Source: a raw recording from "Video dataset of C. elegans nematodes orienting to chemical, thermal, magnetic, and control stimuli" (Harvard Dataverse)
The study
The authors film groups of wild-type adult C. elegans on agar in chemical, thermal, magnetic or control conditions, to compare the behavioural strategies of migrating worms. It is one of many recordings, one per assay, made for centroid tracking; this is the version without track overlays.

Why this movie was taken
It is one thermal assay. Nominally 20-30 N2 day-1 adults, raised at 25 C, were placed together in a droplet at the centre of a 10 cm agar square, at about 23 C in a 0.5 C/cm gradient (20 to 25 C edge to edge) present throughout. Gradient direction in the image is unknown. Worms can crawl away only once the droplet is absorbed; that time is not recorded. USB-microscope greyscale view, no fluorescent marker: worms are small bright curves. Only the central ~36 mm is seen, roughly 56 um/pixel (inferred). 360 frames, 5 s apart, about 30 min (inferred; no timestamps). Undulations are not resolved; clumped worms merge, and worms may leave or re-enter. Background subtraction and dimming of static features also dim worms that stay put and leave dark halos around clumps.

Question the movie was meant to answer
How do worms move and distribute over time from a central release point in a linear thermal gradient, and is there any directional bias?

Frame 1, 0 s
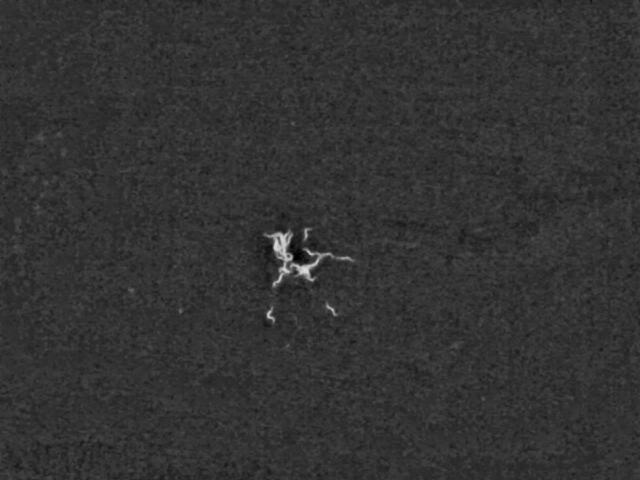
The system is a group of adult *C. elegans* crawling on agar, where each worm drives itself by alternately contracting dorsal and ventral body-wall muscles and steers by switching between forward runs, reversals and turns. Other work shows that the paired AFD neurons sense temperature with great sensitivity and store a memory of cultivation temperature. They feed interneurons such as AIY that adjust turning and heading. At 0.5 C/cm, a millimetre-long worm spans only about 0.05 C, so it probably compares temperatures over time as its head sweeps and it moves. These worms grew at 25 C and start at about 23 C, so memory could favour the warm side. That expectation is weak, because active warm-seeking below the cultivation temperature has been questioned in wild type, whereas cool-seeking above it is well established (PMC1450292). The assay asks whether such a bias emerges over undirected dispersal.

Release has only just begun. Most worms remain tangled in two connected clumps, their bodies overlapping too much to count, while others extend outward from the edges. Three worms already lie apart, each as a separate bent body, one close to the clumps and two a few body lengths away. Since worms can leave only once the liquid is absorbed, the droplet has probably largely gone. One frame shows no headings, and with the gradient axis unknown, these positions say nothing yet about thermal preference.

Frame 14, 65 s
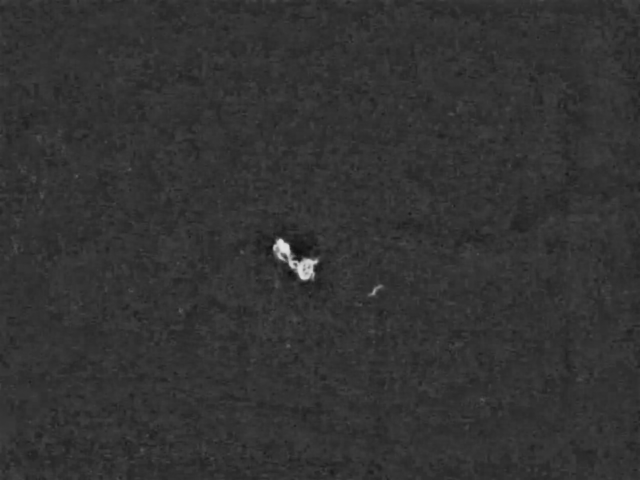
The group is pulling together rather than dispersing. Worms that first extended from or lay near the clumps have drawn in, mostly within the first 45 s, and now form two compact, linked knots. The worm below the clumps probably crawled back and merged; the one above and others that briefly separated also appear to have rejoined. N2 worms are usually solitary on food because of their NPR-1 variant, so social attraction is not the obvious cause. My guess is that a shrinking liquid film draws bodies together by capillarity, aided by contact, entanglement and reversals. The first note's inference that the droplet had largely gone is therefore uncertain.

One worm stays free. It moves outward, lingers, doubles back with its body compact at about 45 s, then travels roughly 3 mm in 20 s. This suggests a reversal and sharp turn followed by a run. Similar behaviour occurs in undirected search, so a single path shows no thermal preference.

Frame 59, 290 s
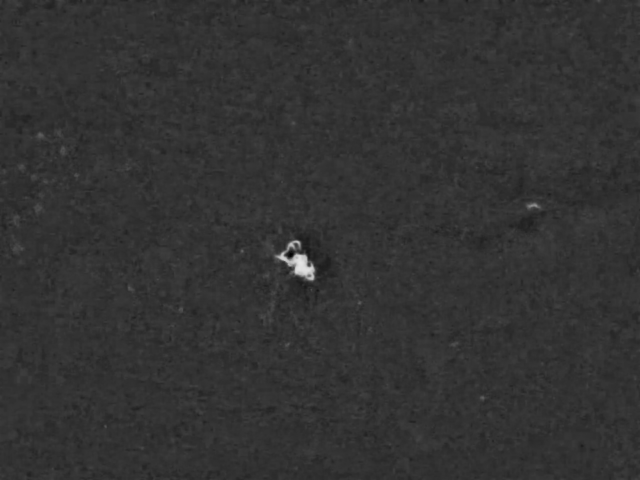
The clustered worms are actively rearranging but still not dispersing. The two knots persist to about 165 s. From about 175 s the upper one loosens into stretched bodies reaching toward its neighbour, and by 290 s most worms share one dense mass with a few looped bodies at its edge. Single bodies come clear of the group near 175, 235 and 265-275 s, and worms splay outward at 215 and 250 s, but all are back in contact within about 15 s. Their muscles are therefore working, and something soon brings them back. That fits residual liquid pulling on bodies that undulate against it, though entanglement or contact-driven reversals remain possible.

The single free worm first comes back to about 3 mm from the group at 90 s, then zigzags outward to nearly 15 mm by 265 s and ends near 13.5 mm. Until 250 s it crawls at about 0.16 mm/s along its path but keeps only a third of that distance as net progress, so it is reversing and turning often. Its roughly 12 mm outward gain from the closest point would span at most about 0.6 °C, a change AFD could detect in other work. Lone N2 worms can also travel directionally for tens of minutes with no stimulus (PMC3818405), so one such path cannot separate thermotaxis from undirected search.

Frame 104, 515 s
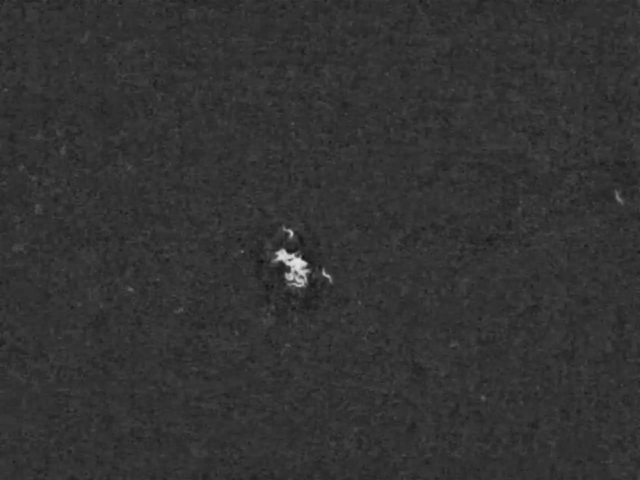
Worms now get clear of the group for longer, as if its hold is being tested more often. Until about 440 s bodies at the edge stretch out and fold back, with brief separations near 335-345 and 385-395 s. By 480 s three bodies lie apart from the mass. At 515 s two are clear of it, roughly a body length away on different sides; the third may have rejoined. Worms within the mass now show separate sinuous bodies with gaps between them. Absorption of the remaining liquid would explain this: as capillary pull fades, undulations could push against agar and drive crawling. Loosening entanglement is an alternative, and since earlier separations reversed, lasting dispersal is not yet established.

The distant free worm keeps crawling at about 0.12-0.13 mm/s but makes under 1 mm of net progress until about 400 s. It then gains distance again, reaching nearly 19 mm from the group at a net 0.04 mm/s. Its path speed barely changes, so turns and reversals, rather than slower crawling, limit its progress. The new departures point different ways, so no shared thermal bias is evident.

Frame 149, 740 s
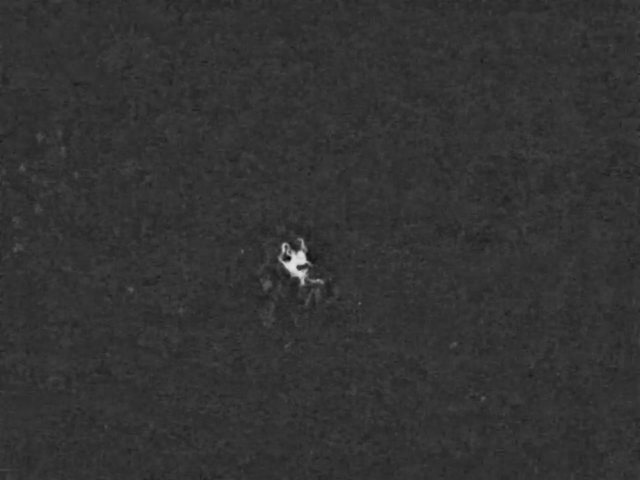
The group is still holding most of its worms, but those that step clear now stay out for tens of seconds. Of the two that stood apart, the upper one rejoins by about 585 s, after another worm meets it there. The other does not simply rejoin: what is probably the same animal skirts the group, crawling round its lower side between about 560 and 620 s, then lingers about a body length away until about 695 s before merging. From about 675 s another worm works out on the other side, to nearly 3 mm, and returns by about 735 s, so that by 740 s no clearly separate worm remains nearby. Such short excursions would fit a persistent wet boundary drawing worms back. Frequent reversals are an alternative: in other work, worms recently removed from food search locally for many minutes. Faint shapes below the mass appear where these worms lingered and stay after they leave, so they are probably marks in the agar rather than worms.

The distant worm shuttles within about 3 mm at the edge of view, crawling about 20 mm along its path for 1 mm of net progress, probably by reversing and turning. It is last seen at the border at 720 s and most likely crawled out. One exit gives no evidence of a group thermal bias.

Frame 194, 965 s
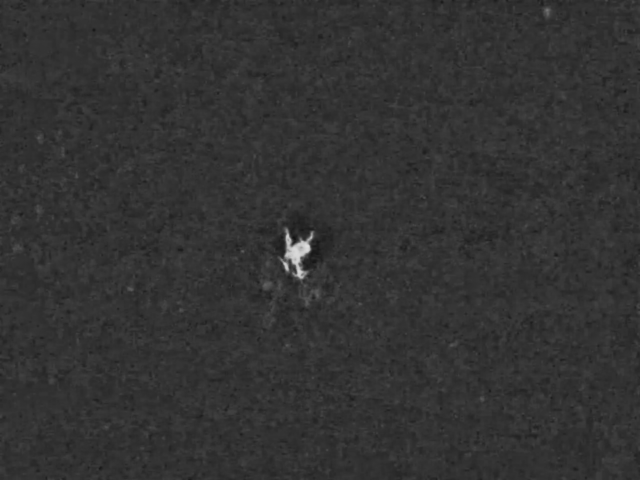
One worm has broken free of the group, the first lasting departure since the original free worm. It stands clear by about 765 s, is about 3 mm from the mass at 780 s, and reaches roughly 19 mm by 965 s. It crawls at about 0.17 mm/s throughout, so the slower outward stretch between about 825 and 870 s comes from winding and doubling back near 10 mm, not from weaker crawling. Once clear it moves normally, so impaired locomotion is unlikely to explain the others' confinement. A wet boundary that worms cross only occasionally remains plausible.

The remaining worms stay bunched, stretching out and folding back, while one body lies beside the mass across a narrow gap that does not yet count as escape. The runner's net outward gain spans at most about 0.8 °C, enough for thermosensory guidance, but lone N2 worms also keep a direction for tens of minutes without any stimulus (PMC3818405). The first worm and this one went out on the same side, on bearings roughly 30 degrees apart. Two animals are too few to tell a thermal bias from chance.

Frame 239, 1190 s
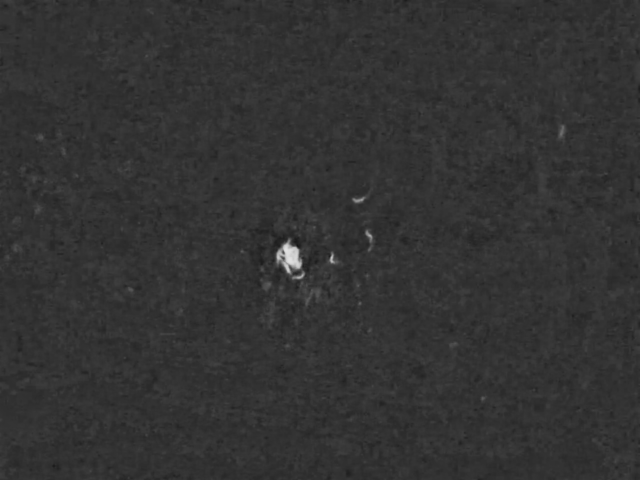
The group is shedding worms more readily, but those that get out search locally rather than running off. By 1000 s three bodies lie clear of the mass; from 1040 s one, probably the same worm throughout, stays about 4.5-7 mm out, gaining distance until about 1110 s and then curving back. Others appear closer in, and three sit 2-5 mm away at 1190 s. Since these worms are well beyond any droplet edge, their lingering probably reflects reversals and turns, as in the local search known after removal from food. The remaining worms splay outward at 1150 s, yet bunch tightly again by 1190 s, so residual liquid or entanglement may still hold them.

The distant runner also turns back: it crosses nearly 8 mm in 40 s, about 0.19 mm/s, doubles back, then shuttles between about 14 and 18 mm out. Its earlier outward run was therefore not sustained. The recent escapes mostly share its side, a possible hint of bias, but a local exit from the wet patch could produce the same pattern.

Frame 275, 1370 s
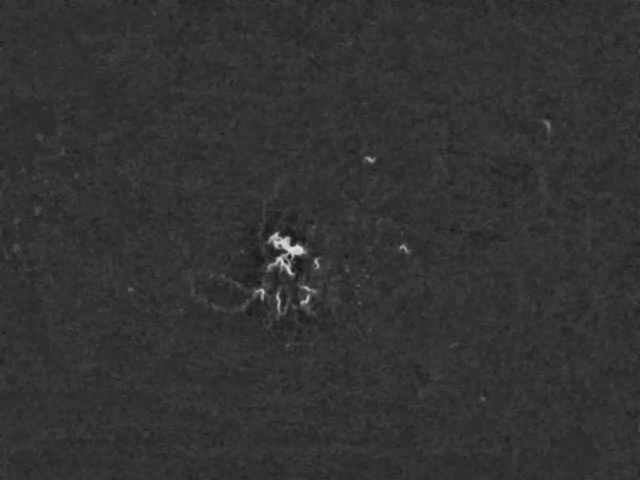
The group is now loosening for longer than in earlier excursions. At 1220 s most worms are still bunched, and by 1250 s they splay outward. From 1280 s on, several bodies stay clear of the mass at each view, and by 1370 s about five lie roughly 2-3 mm out while the remaining clump thins into distinct bodies. Final absorption of the liquid probably lets undulating bodies grip agar, but some worms may yet rejoin.

Escapees often turn back. One leaves faint traces of its path, perhaps furrows or dragged moisture, curving out about 6 mm and round to end beside the group by 1370 s. That smooth loop suggests a gradually curved run rather than reversal. Another leaves on a different side and arcs round past the two worms lingering farther out, reaching nearly 8 mm. The distant runner shuttles within a few millimetres, still about 16 mm away.

Departures now cover several sides, weakening the earlier hint of a shared bias and favouring local search over strong thermotaxis.

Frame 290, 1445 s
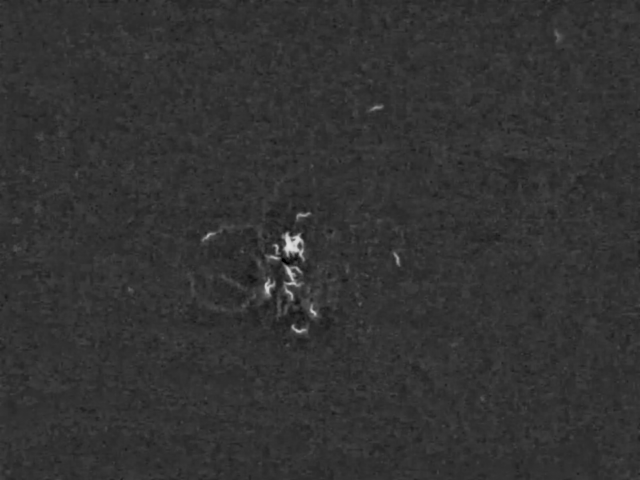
The group is now thinning as more worms get out, which strengthens the view that the wet hold is failing. At 1370 s a broad clump held most worms; by 1445 s it is a smaller looped knot, with separate sinuous bodies strung below it and beside it, though contact still joins some of them. One worm frees itself from the upper edge at about 1410-1420 s and runs about 4.5 mm out at a steady 0.1 mm/s, curving slightly and leaving a faint track like the earlier loop's, which persists. Others work outward to nearly 5 mm on the lower side, and another stands clear above the knot.

Among the distant worms, the runner reverses its slight inward drift near 1410 s and heads out at about 0.14 mm/s, reaching 19 mm. A second reaches about 10.5 mm at 1415 s, then turns; a third lingers around 6 mm. Such mixed runs and turns suggest individual search states rather than shared thermal steering. Early departures are still few, so a weak bias cannot be excluded.

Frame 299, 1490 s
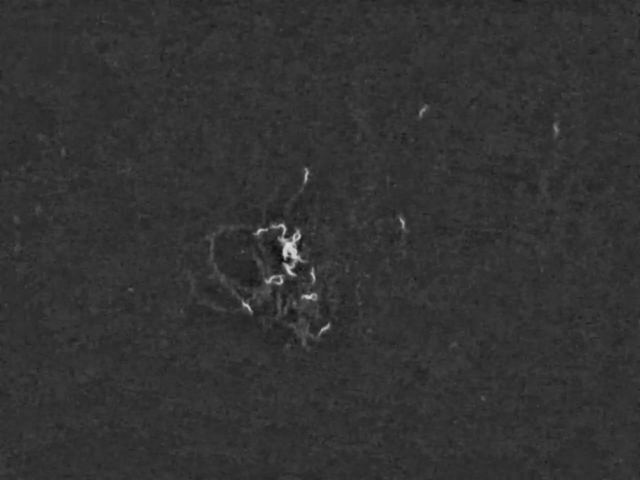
The escaped worms are turning back about as often as they run. The worm that had run out from the upper edge hesitates until about 1450 s, turns sharply, then crawls at roughly 0.12 mm/s in an arc about 4 mm from the knot, extending its faint track. A worm standing just above the knot becomes compact at 1475 s and then heads back, consistent with an omega turn, in which a deep body bend reverses heading. Two looped bodies below the knot may be similar turns, or overlapping worms.

Farther out, one worm moves inward to 7.6 mm, makes a U-turn and reaches nearly 11 mm; the distant runner returns from 19 to 16 mm.

One fresh escapee runs above the group at about 0.12 mm/s while the knot persists. Turning this frequent and opposite headings probably reflect local search, with no visible shared thermal bias.

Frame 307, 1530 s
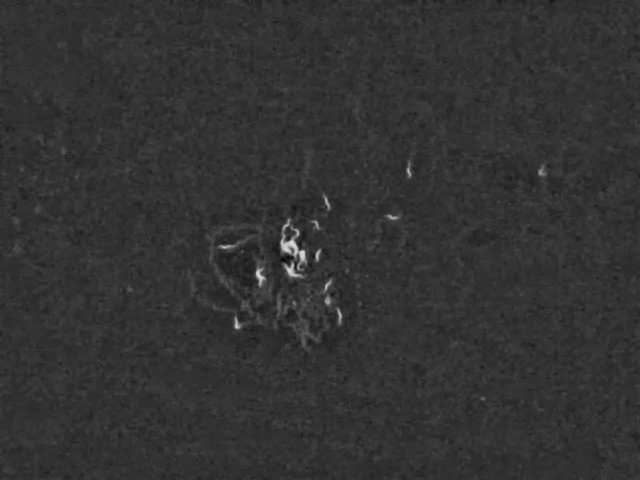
The escaped worms are mostly turning back, while the knot keeps shedding worms. The worm that ran out above the group slows, bends sharply at about 1505 s and is compact by 1510 s. It then heads back at roughly 0.14 mm/s, a sequence fitting an omega turn. The arcing worm below the loop does much the same, becoming compact at 1510 s and setting off in the opposite direction.

Farther out, one worm reaches about 11 mm, reverses course and comes in to 8 mm at about 0.13 mm/s. The runner crawls at nearly 0.2 mm/s until 1505 s, but mostly across the outward line, then slows its net progress and ends about 15 mm out. For a time these two travel roughly parallel. That could be chance overlap in local search or a shared response to the gradient; two worms cannot separate the two.

Two bodies leave the knot's upper and outer edges. Beside it, two worms meet and overlap for at least 15 s, so contact alone can probably delay separation, supporting the entanglement alternative alongside residual liquid.

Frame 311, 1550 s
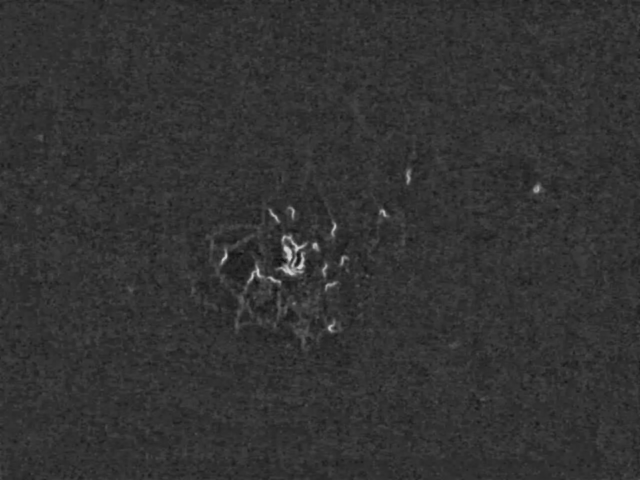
The knot is giving up worms faster, and by 1550 s about a dozen or more separate bodies lie around it, probably as many as remain in it. Two worms leave its upper edge, cross at 1535 s and then diverge about 2 mm out, and another emerges on the looped-track side. The remaining bodies lie side by side with gaps between them, as a thinning liquid film might align them, though crowding could too.

Free worms still mostly search nearby. The arcing worm returns at about 0.13 mm/s to meet bodies beside the knot. One below becomes hooked, then curled, at 1545–1550 s, probably an omega turn. The runner, about 14 mm out, ends compact, and two intermediate worms gain little net distance.

Two worms beside the knot overlap around 1540 s but part by 1545 s, so contact alone now looks a weaker explanation for prolonged confinement than the last note suggested. With departures on several sides and worms returning, no shared thermal heading is apparent.

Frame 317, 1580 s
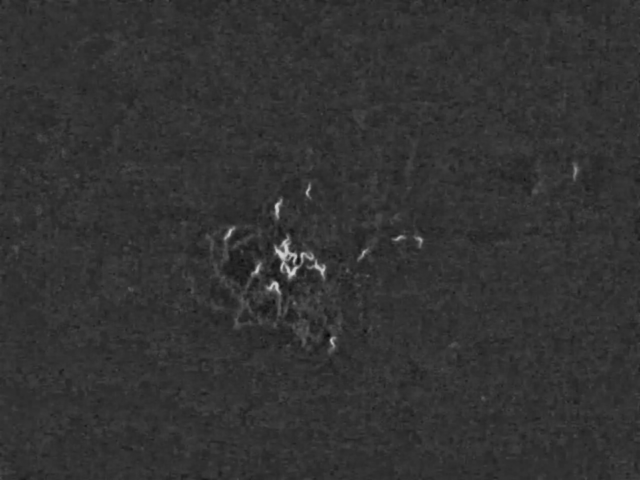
The knot is opening up without shedding many more worms, so the last note's faster release was not sustained. By 1580 s its core has unfolded into a looser chain of sinuous bodies. Part of that chain is returning worms: one beside the knot moves away until about 1565 s, then doubles back to join others at its edge.

Contacts have mixed outcomes. About 5 mm out, a fresh departure meets an intermediate worm at 1570 s; within 10 s one heads outward and the other inward. They either crossed or reversed on touch, which head mechanosensory neurons can trigger in other work. Above the knot, two worms meet and still look joined at 1580 s, so contact can probably prolong association away from the clump.

Below, one worm straightens, hooks and compacts by 1570 s, then moves away, fitting a reversal and omega turn. The runner gains about 2.5 mm by 1570 s, then stalls. Headings remain mixed, with no shared thermal bias.

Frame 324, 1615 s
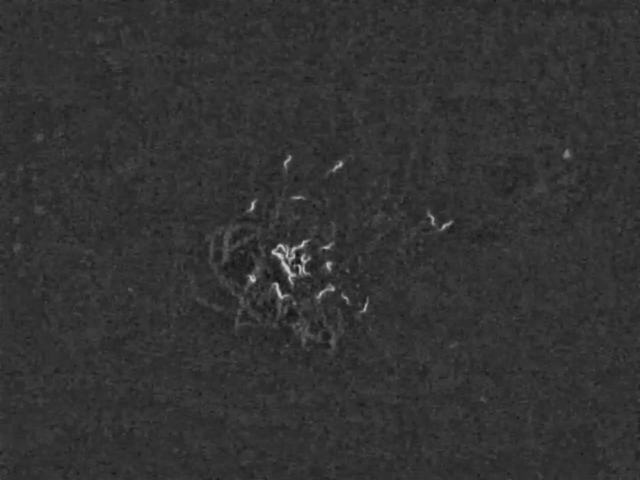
The knot is again shedding worms, mostly along one side: by 1615 s about 14 separate bodies lie outside it, and a looser tangle of perhaps ten or more remains. Escape still isn't assured, because one worm that frees itself from the upper edge curls at about 1600 s and returns, fitting an omega turn.

The two worms that looked joined above the knot part by 1600 s and are about 2 mm apart by 1615 s, so the last note overstated how long contact holds worms together. Farther out, the intermediate pair meets at 1585 s, coils together at 1590 s and separates by 1600 s, but they end nearly touching again, probably through turns that keep them nearby.

Another worm runs out at about 0.12 mm/s until 1605 s, then backtracks, probably by reversing. On the looped track, one stops and doubles back, while the runner gains little about 17 mm out. Several returns interrupt outward runs, so local search remains the better reading than shared thermotaxis, though the farthest worms do share a side.

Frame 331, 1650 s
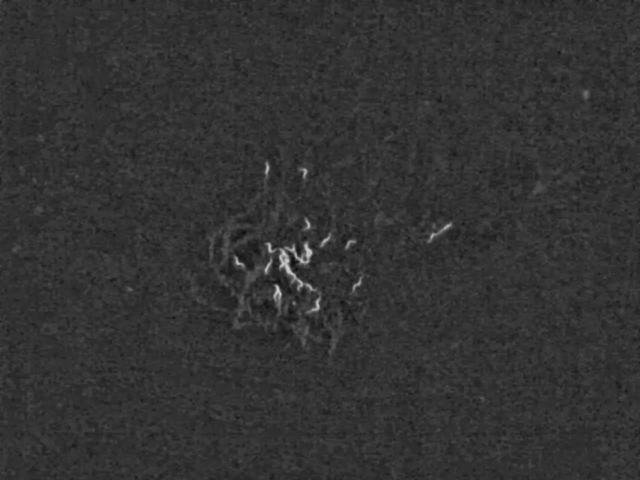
The group is churning rather than dispersing, because exits and returns roughly balance. About 13-14 bodies lie outside the knot, much as before. The knot itself draws into tight loops until 1630 s, then unfolds by 1650 s into a chain of bodies trailing to one side. That chain still touches at several points, so residual moisture or entanglement may still slow it.

The clearest return is a worm above the group, which crawls almost straight inward from nearly 6 mm to about 2 mm at roughly 0.12 mm/s. Three others near the group become curled or compact between about 1615 and 1630 s: two then head away and one heads back, fitting omega turns. Another worm slowly gains about 2 mm outward.

The intermediate pair, 8-9 mm out, stays within a body length throughout and overlaps again by 1645 s. Association can therefore outlast brief contact well away from the droplet, so my dismissal at 1615 s was too general.

The runner gains distance to over 19 mm, then retreats slightly. Opposing headings still favour local search over shared thermotaxis.

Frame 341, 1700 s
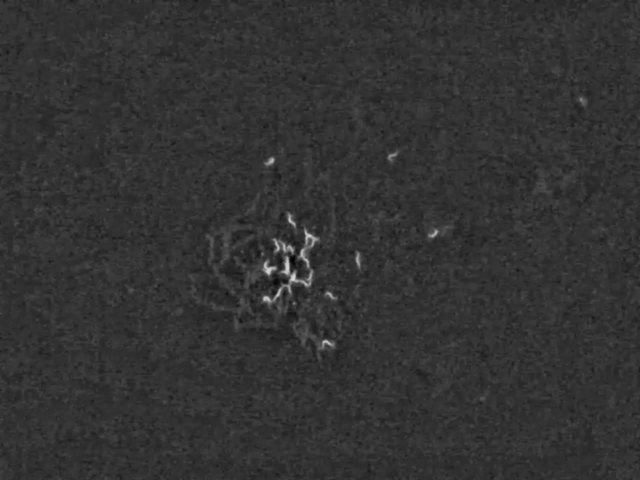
Worms near the release point are linking up again, so by 1700 s only about eight bodies lie clearly apart, down from 13-14, while the rest form an open network about 3 by 4 mm across. Some of this is true return: the worm beside the looped track rejoins by about 1675 s, and the pair below the knot comes back into contact by 1690 s. Much of it is short-range contact, because the amount of worm lying more than about 2.5 mm from the centre falls by only one or two animals. Individual bodies are visible with gaps between them, so capillary pull alone fits less well; frequent turning, contact or moisture left near the release point could all bring worms together.

One worm runs out at about 0.12 mm/s, compacts at 1685 s and returns at the same pace, fitting an omega turn. Another curls into a ring above the group, then sets off the opposite way, and a third hooks about 5 mm out on the lower side.

The intermediate pair separates by 1675 s. One worm runs nearly 4 mm from its partner, then turns, while the other lingers, so their association was temporary. The runner gains nothing, about 18-19 mm out. Local search still explains this better than thermotaxis.

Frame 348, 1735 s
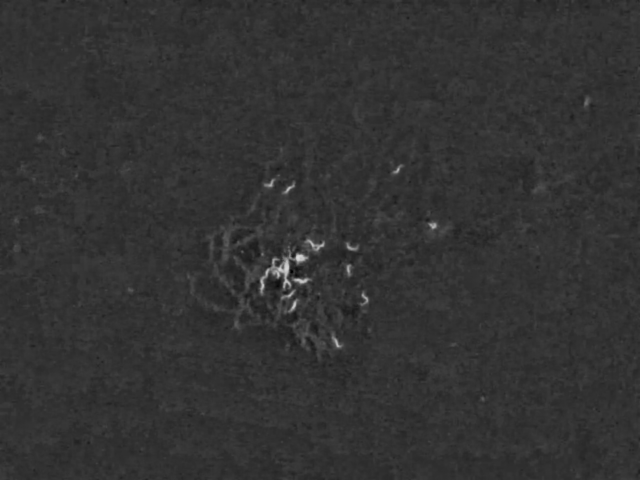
The group is loosening again without spreading farther, so the linked network seen at 1700 s was temporary. Clearly separate bodies rise from about eight to about twelve. One worm leaves the knot's upper edge by 1710 s, crawls out at roughly 0.13 mm/s, then stalls after 1725 s, and two others stand free below the knot by 1735 s. The knot still holds overlapping bodies, including a bright compact one that is either tightly coiled or several worms together.

Outside, worms keep changing direction. One runs outward until 1720 s, then largely retraces its path at about 0.13 mm/s, probably by reversing. Above the group, one compacts at 1725 s and leaves on a new heading, fitting an omega turn. The intermediate pair and the runner gain nothing, the latter staying near 19 mm.

Nearly all the free worms lie on one half of the field, while faint tracks opposite are vacant. That could be weak thermal bias, but so few turning worms cannot show it.

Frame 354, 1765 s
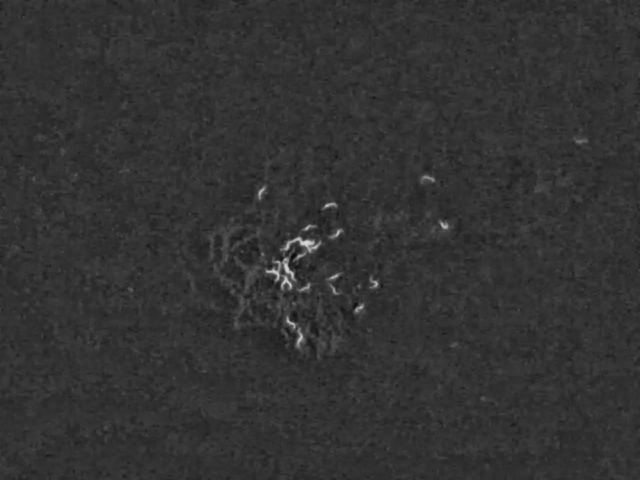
The group is opening up further, yet worms near it still turn about as often as they run. By 1765 s about 14 bodies stand apart, and the knot has drawn out into an upper chain and a lower cluster with a gap between them. The compact bright body unfolds into a loop by 1745 s, so it was probably coiling actively.

Two worms leave the lower edge one behind the other at about 0.12 mm/s, then stall after 1755 s. A third closes into a ring at 1745 s and departs on a new heading, fitting an omega turn, and another curls just above the knot and returns to it. Two worms meet around 1745–1750 s and part by 1760 s, so this contact was again brief.

Farther out, the runner crawls about 2.7 mm mostly across its earlier line, then turns slightly inward, ending near 18 mm. Occupancy remains one-sided, but these mixed headings still favour local search over shared thermotaxis.

